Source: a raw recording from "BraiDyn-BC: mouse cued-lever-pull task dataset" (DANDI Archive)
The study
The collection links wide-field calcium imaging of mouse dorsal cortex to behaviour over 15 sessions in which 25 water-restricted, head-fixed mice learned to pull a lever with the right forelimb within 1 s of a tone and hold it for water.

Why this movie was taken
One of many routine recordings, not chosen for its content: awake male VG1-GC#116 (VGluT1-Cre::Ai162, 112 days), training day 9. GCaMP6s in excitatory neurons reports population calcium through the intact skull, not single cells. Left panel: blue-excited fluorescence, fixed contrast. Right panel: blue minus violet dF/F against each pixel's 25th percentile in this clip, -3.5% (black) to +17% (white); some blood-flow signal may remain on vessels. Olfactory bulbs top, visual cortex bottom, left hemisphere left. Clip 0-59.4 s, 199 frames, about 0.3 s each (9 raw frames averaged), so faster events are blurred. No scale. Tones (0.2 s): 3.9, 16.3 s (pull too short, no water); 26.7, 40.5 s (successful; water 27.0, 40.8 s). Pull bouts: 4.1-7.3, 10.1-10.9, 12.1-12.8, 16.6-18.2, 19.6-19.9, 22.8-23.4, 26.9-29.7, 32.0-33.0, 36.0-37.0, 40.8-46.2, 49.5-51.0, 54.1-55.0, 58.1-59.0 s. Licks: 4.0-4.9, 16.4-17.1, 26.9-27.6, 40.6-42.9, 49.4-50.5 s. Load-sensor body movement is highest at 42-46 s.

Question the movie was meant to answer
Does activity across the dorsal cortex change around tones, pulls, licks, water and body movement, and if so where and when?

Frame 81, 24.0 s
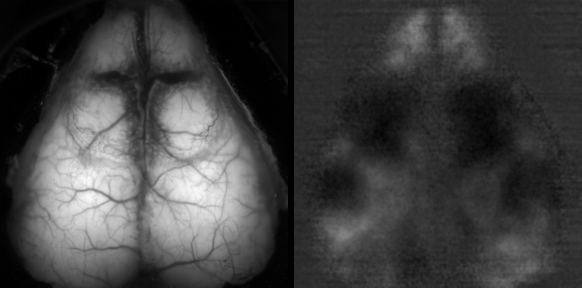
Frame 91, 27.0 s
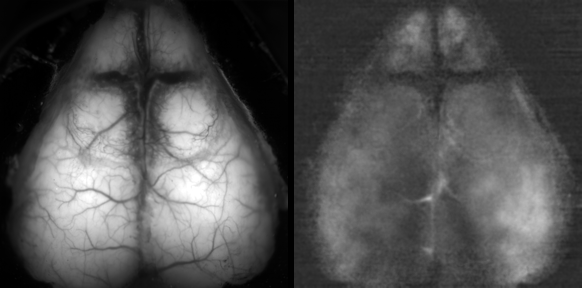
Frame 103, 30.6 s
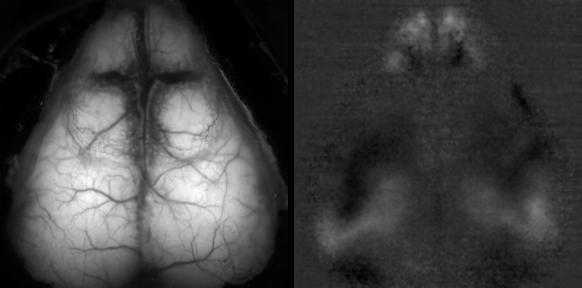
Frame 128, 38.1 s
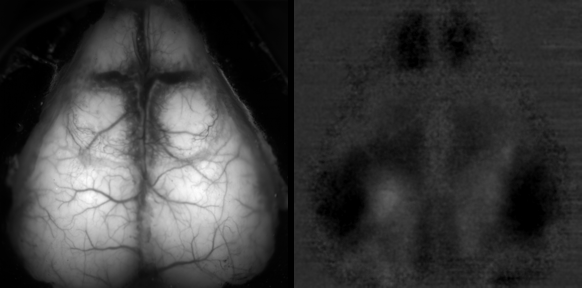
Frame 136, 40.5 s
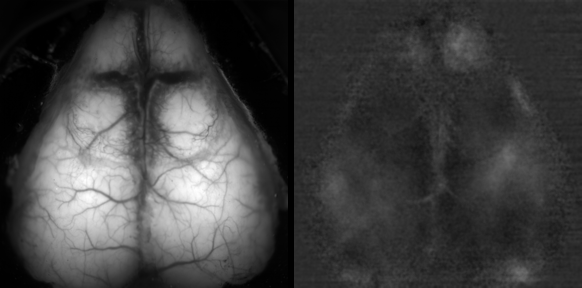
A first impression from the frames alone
After movement, lateral and parietal cortex swap states: lateral trough with active parietal patch, then the reverse. The notes describe lateral troughs that refill, but the neighbouring parietal cortex often changes in the opposite direction. At 20.1 s parietal cortex is active around a dim left lateral core, and by 21.9 s the left parietal patch is dark with a raised lateral rim. At 24.0 s the left lateral trough sits beside active parietal cortex, and by 25.2 s parietal cortex is low while a right lateral focus emerges. At 55.8 s the left parietal focus borders a deep lateral trough, and by 57.6 s paired parietal patches are dark while lateral cortex is recovering. One global return to baseline would not produce such a reversal. Inference: neighbouring body representations may be suppressed and released in sequence after movement, by cross-area inhibition or by a switch from limb feedback to whisking. The swap is not equally clean on both sides or after every pull.

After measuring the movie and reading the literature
Whisker and limb cortex go out of step
In one recording of one mouse, after 5 to 8 of 9 lever pulls (depending on the time window), the presumed whisker areas of the cortex brightened again while the neighbouring presumed limb and trunk areas were still fading; the cause is untested, and three other mice did not clearly do the same.

What could not be tested comes first: there was no whisker or paw video, no atlas and no full session, so area names and cause are inferred. The strict swap was not clearly repeated in five other movies.

In this recording it is there. After a pull, a dim lateral region (probably whisker cortex) lies beside a still active parietal patch (probably limb and trunk cortex); a second or so later the patch is dark and lateral cortex has brightened. Of nine releases followed by a pause, lateral rose while parietal fell in 5 from +1.2 to +2.4 s and in 8 in the best window, where shifted events reached at most 5. The shifts overlap, so this is good but not strong evidence. The release at 51.0 s does not fit. By 1.5-2.7 s parietal was itself rising in 3 of 9.

It is not a seesaw. Lateral and parietal cortex correlate positively, and the lead vanishes in derivatives. Even left against right lateral cortex, meant as a negative control, was out of step in 4 of 9 here and 7 of 13 in the day-14 movie. Darkness is relative to a 25th percentile, so suppression is not shown.

The quiet moments suggest two systems. Before the 16.3 s tone, with almost no body movement, left lateral cortex climbed to nearly 10% while parietal stayed low; medial frontal foci rose too, as did other frontal cortex, less strongly. Parietal follows the movement sensor more than lateral does in 6 of 6 movies, and lateral stays coupled to the medial frontal foci with other areas removed in 6 of 6. Whisker sensory and motor cortex are known partners. But frontal cortex does not oppose parietal in the same mouse's other two movies, the rise before a pull is small or absent elsewhere, and the dark bulb in pauses is unexplained. Inhibition between areas is untested and not needed.

Could processing have made it? Averaging nine raw frames cannot reverse signs over a second. The baseline sets what looks dark, but not the direction of change. The one-minute excerpt limits the sample. Blood flow is the real worry: violet regression leaves 1 of 9 at the fixed window but 7 of 9 in earlier ones, blue alone gives 4 and 6, and inverted violet follows a similar sequence. Pauses were too alike to tell release from preparation.

The source paper, a data descriptor, does not report this in what I read. The nearest opened paper, PMC9671502, shows slow limb-cortex oscillations and reduced movement before pulls. What remains new is a modest release-aligned sequence in one mouse.

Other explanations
1. Cross-area inhibition, limb on whisker cortex (about 7%): no causal test possible. For: opposite changes in 5-8 of 9. Against: areas correlate positively, also given frontal activity, in 6 of 6 movies; both rise in strong pulls; only excitatory-cell calcium is seen.
2. One global return with different decay times and slow GCaMP6s decay (about 12%). For: lateral and parietal both fall after release, parietal starts higher and keeps fading; zero derivative lag. Against: lateral climbs 1.2-6.2% in 8 of 9 from +0.9 to +2.7 s while parietal falls. It may explain the parietal half fully.
3. Residual blood flow (about 8%). For: the fixed-window count drops to 1 of 9 with violet regressed; inverted violet alone reaches 8 of 9 in its best window (3 of 9 at the fixed one), so blood flow or violet-channel calcium follows a similar sequence. Against: blue alone 6 of 9, weights 0.5-2 give 7-8 of 9, regression still 7 of 9 in earlier windows. Fitted slopes are negative (-0.39 to -1.19), so this regression probably removes calcium-linked signal. The authors' session-wide filtered version was not testable.
4. Preparation for the next pull instead of aftermath of release: gaps are all 2.8-3.8 s, so inseparable; changes timing label, not the two-system reading.

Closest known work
Nearest opened: PMC9671502 (by keyword passages), self-initiated lever pulls with wide-field calcium imaging. Same: slow limb and motor cortex oscillations imposed by repeated pulls, a negative phase and fewer body movements before a pull, barrel and limb areas extracted. Differs: aligned to pull and used for decoding. Left as new: after release, lateral recovery while parietal is still falling, in one recording. PMC10986998 (opened): forelimb and hindlimb cortex best separates moving from resting; no lateral counterpart in passages read. PMC5196025 (opened): wS1 and wM1 interact in whisking initiation; supports the frontal-lateral pairing. PMC10860602 (opened): whisking activity in wS1 depends on thalamus and wS2, not wM1. PMC7026117 (opened): spontaneous forelimb, hindlimb and whisker motifs are separable; no pull sequence. Recalled leads only: Mohajerani 2013 (alternating cortical motifs), Vanni 2017 (cycling modules); a guessed id was unavailable and searches did not find them, so they may already cover the general idea.

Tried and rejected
Simple anticorrelation: raw r positive; regressing the global signal gives -0.37/-0.33 but that step favours negative values. Lead in derivatives: zero. Fixed window alone: chosen after seeing averages, so replaced by a window-corrected test. Violet regression as refutation: fails at the fixed window, survives in earlier ones. Left/right lateral as a clean negative control: not clean. ROIs in other mice placed by eye from variance maps. Load sensor only in 2 s means.

